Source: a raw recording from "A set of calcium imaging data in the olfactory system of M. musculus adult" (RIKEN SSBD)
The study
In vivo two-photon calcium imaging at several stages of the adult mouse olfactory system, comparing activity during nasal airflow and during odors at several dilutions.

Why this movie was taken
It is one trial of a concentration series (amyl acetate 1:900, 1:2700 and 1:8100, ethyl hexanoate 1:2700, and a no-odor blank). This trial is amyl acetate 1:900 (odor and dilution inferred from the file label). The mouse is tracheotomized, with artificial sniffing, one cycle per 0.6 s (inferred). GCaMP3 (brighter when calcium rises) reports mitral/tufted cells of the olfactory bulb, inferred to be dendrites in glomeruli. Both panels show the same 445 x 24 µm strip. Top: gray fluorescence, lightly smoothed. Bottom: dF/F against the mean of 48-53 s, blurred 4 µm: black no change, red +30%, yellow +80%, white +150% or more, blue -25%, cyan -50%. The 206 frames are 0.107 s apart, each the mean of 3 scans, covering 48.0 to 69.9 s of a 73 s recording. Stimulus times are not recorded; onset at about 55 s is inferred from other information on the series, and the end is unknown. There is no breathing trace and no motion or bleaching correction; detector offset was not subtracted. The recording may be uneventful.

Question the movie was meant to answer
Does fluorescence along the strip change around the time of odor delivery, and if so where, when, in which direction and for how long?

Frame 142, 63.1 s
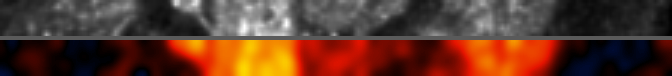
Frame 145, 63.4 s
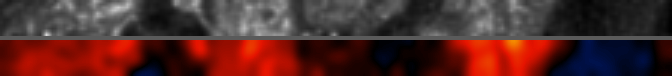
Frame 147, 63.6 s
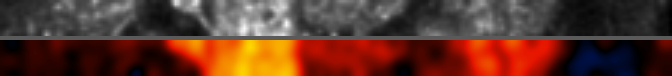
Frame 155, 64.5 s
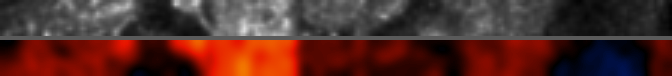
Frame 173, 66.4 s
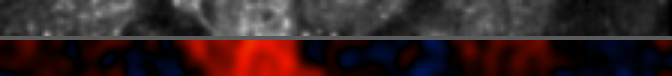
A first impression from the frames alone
Airflow-paced activity returns about twice as large after the probable odor end and persists for at least 8 s. Seen: before the odor this glomerulus swings about 9% either side of its mean every 0.6 s. It loads smoothly during the odor and sinks to about 14%. From about 61.6 s it swings once per sniff with peaks growing to 46, 54 and 62%, then declines slowly and is still raised at the end. The notes find no such late rhythm in the blank trial. Established: olfactory sensory neurons can respond to airflow pressure, and this shares the cAMP cascade used for odor. Inference: the odor may leave the sensory cilia or their terminals primed, so the same airflow evokes more release. The growth over three cycles would then reflect recovery from adaptation. Release from inhibition and residual odor remain alternatives.

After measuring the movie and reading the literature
Sniff-paced glomerulus rhythm doubles after the odor ends
In one strip of smell-processing brain, probably from one mouse, two patches that pulse weakly with each artificial sniff of plain air pulsed 1.2 to 3.6 times more strongly for at least 8 seconds after an odor response ended, in four of four odor trials but not in the single no-odor trial; the cause is untested.

The cause of this effect is untested: there is no odor meter, airflow trace, sensory-axon recording or block of inhibition, and one strip, probably one mouse, with one blank.

What is seen is firm. Plain air pulled through the nose every 0.6 s drives a small calcium rhythm in several glomeruli. In G2 the swing per sniff goes from 0.141 dF/F before amyl acetate to 0.350 after it and is still 2.4 times baseline near the end of the file. It is not motion, flicker, saturation or repeated frames, and frame averaging or offset should not create it. G2 and its neighbor G3 gain in 8 of 8 odor glomerulus-trials and 0 of 2 in the blank.

Two details change its meaning. The swing is nearly full in the first cycle, with rising troughs lifting the peaks, so recovery from adaptation is not needed. And G3, which neither odor excites, loses half or more of its rhythm during odor and then overshoots, 4 of 4 trials. Glomeruli that pulse with the odor show a clear gain in 0 of 9 cases. This speaks against priming of odor-activated sensory cells as the common cause, and fits a rebound when odor-evoked inhibition lifts (0.45).

Several measurements go against a tidy rule. G2 was itself excited, and its rhythm was clearly reduced during odor in only 2 of 4 trials. G1 gains for about 4 s after amyl acetate in 3 of 3 trials though its rhythm was unchanged by the odor, and reads 1.15 in the blank. Loss of rhythm beyond the blank occurs in only 3 of 9 odor-driven cases; G5 also drops in the blank. Most important, G2's late phase relative to G3 does not return to its airflow value in 3 of 3 amyl acetate trials but lies shifted toward the odor value. Residual odor therefore stays a serious rival for G2 (0.28). Against it, in the one ethyl hexanoate trial G2 falls and then rises again at a phase shifted away from the odor value while odor-driven G1 is below baseline; and G3 gains although odor suppresses it.

Post-odor afterimages, with rebound and suppression, are published for mouse mitral/tufted glomeruli (PMC13066794). What is left as new is narrow: the per-sniff size and phase of such activity under paced airflow, in two glomeruli. The likely source paper and Patterson 2013 could not be opened and may already show it. An odor-free second air line, a pause in airflow after odor, and sensory-axon imaging in G2 and G3 would separate the accounts.

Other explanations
1. Residual odor in a very sensitive G2, 0.28. For: G2 responds at least as strongly at 1:8100 as at 1:900; in 3 of 3 amyl acetate trials its late phase relative to G3 (-4, -7, -5 deg, s.e. 1-2) has not returned to the airflow value (-19, -26, -42) and is shifted toward the odor value (27, 8, -3; the last +-20); incomplete odor clearance is a known cause of post-odor transients (PMC6597857). Against: G4 is near baseline by 66 s while G2 stays up; in 1 of 1 ethyl hexanoate trials G2 falls to 0.11, then rises again to 0.26 at a phase (-31) shifted away from the odor value (+39) and past the pre value (-19), while odor-driven G1 is below baseline; G3 is suppressed by odor, yet gains. It cannot easily explain G3.

2. Sensory-neuron origin, 0.17: priming of odor-activated cells (the reader's idea) or rebound of odor-inhibited cells. Against priming: G3 gains without odor excitation (4 of 4); strongly odor-driven G4 (amyl acetate, 3 of 3) and G1 (ethyl hexanoate, 1 of 1) do not gain. Priming confined to G2's receptor, and sensory rebound in G3, remain possible. No axon data here.

3. Rise in airflow after odor, 0.05. For: G1, G2 and G3 all gain just after odor, in amyl acetate. Against: blank G2 and G3 unchanged (0.95, 1.02), G1 back to 0.98-1.03 by 65.6 s while G2 and G3 stay up, G1 down in ethyl hexanoate. Unequal valve use in the blank cannot be excluded.

4. Indicator gain on a raised calcium level as sole cause, 0.05. At similar mean dF/F (0.32-0.6) main and 1:2700 G2 swings are 0.11-0.21 in odor and 0.29-0.38 after. May contribute.

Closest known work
Nearest opened: PMC13066794. Mouse mitral/tufted glomerular imaging; OFF responses anticorrelated with ON responses, rebound after suppression, suppression of formerly active glomeruli, odor information for 10 s or more; release from inhibition proposed. Same: compartment, duration, rebound in G3. Differs: awake mice. Left as new: the per-sniff amplitude and phase of the post-odor activity under paced airflow, not found in the passages read; and a glomerulus (G2) that is both strongly ON and enhanced after.
PMC3761593 (Patterson 2013, PNAS odor afterimage): not available, known from citations; could already contain this.
PMC7378796 (opened): sniff-locking without odor; no post-odor change in passages read.
PMC3578271 (opened): OFF responses in juxtaglomerular neurons; different cells.
PMC4585128 (opened): reduced responses after 30 s odor by peripheral adaptation; opposite sign, tested with odor.
PMC6597857 (opened): small post-odor transients ascribed to incomplete clearance; supports rival 1.
PMC13116878 (opened): glomerular basal and airflow activity; no post-odor airflow gain in passages read.

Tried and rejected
Motion, duplicated frames, saturation, flicker. Absolute phase as proof of airflow drive: dropped, since period estimates (0.600 vs 0.605 s) blur it over 14 s; replaced by phase relative to G3, which came out against a full return to the airflow phase in 3 of 3 amyl acetate trials. G3-referenced pre-odor phase also drifts between trials (-19 to -52). A general opponent rule: dropped (3 of 9). 'G1 unchanged' as an airflow control: withdrawn, because lock-in shows a brief G1 gain in 3 of 3. G2 spatial map: split-half reliability only 0.22-0.50, weak. First registration run gave only warnings, redone in a check.

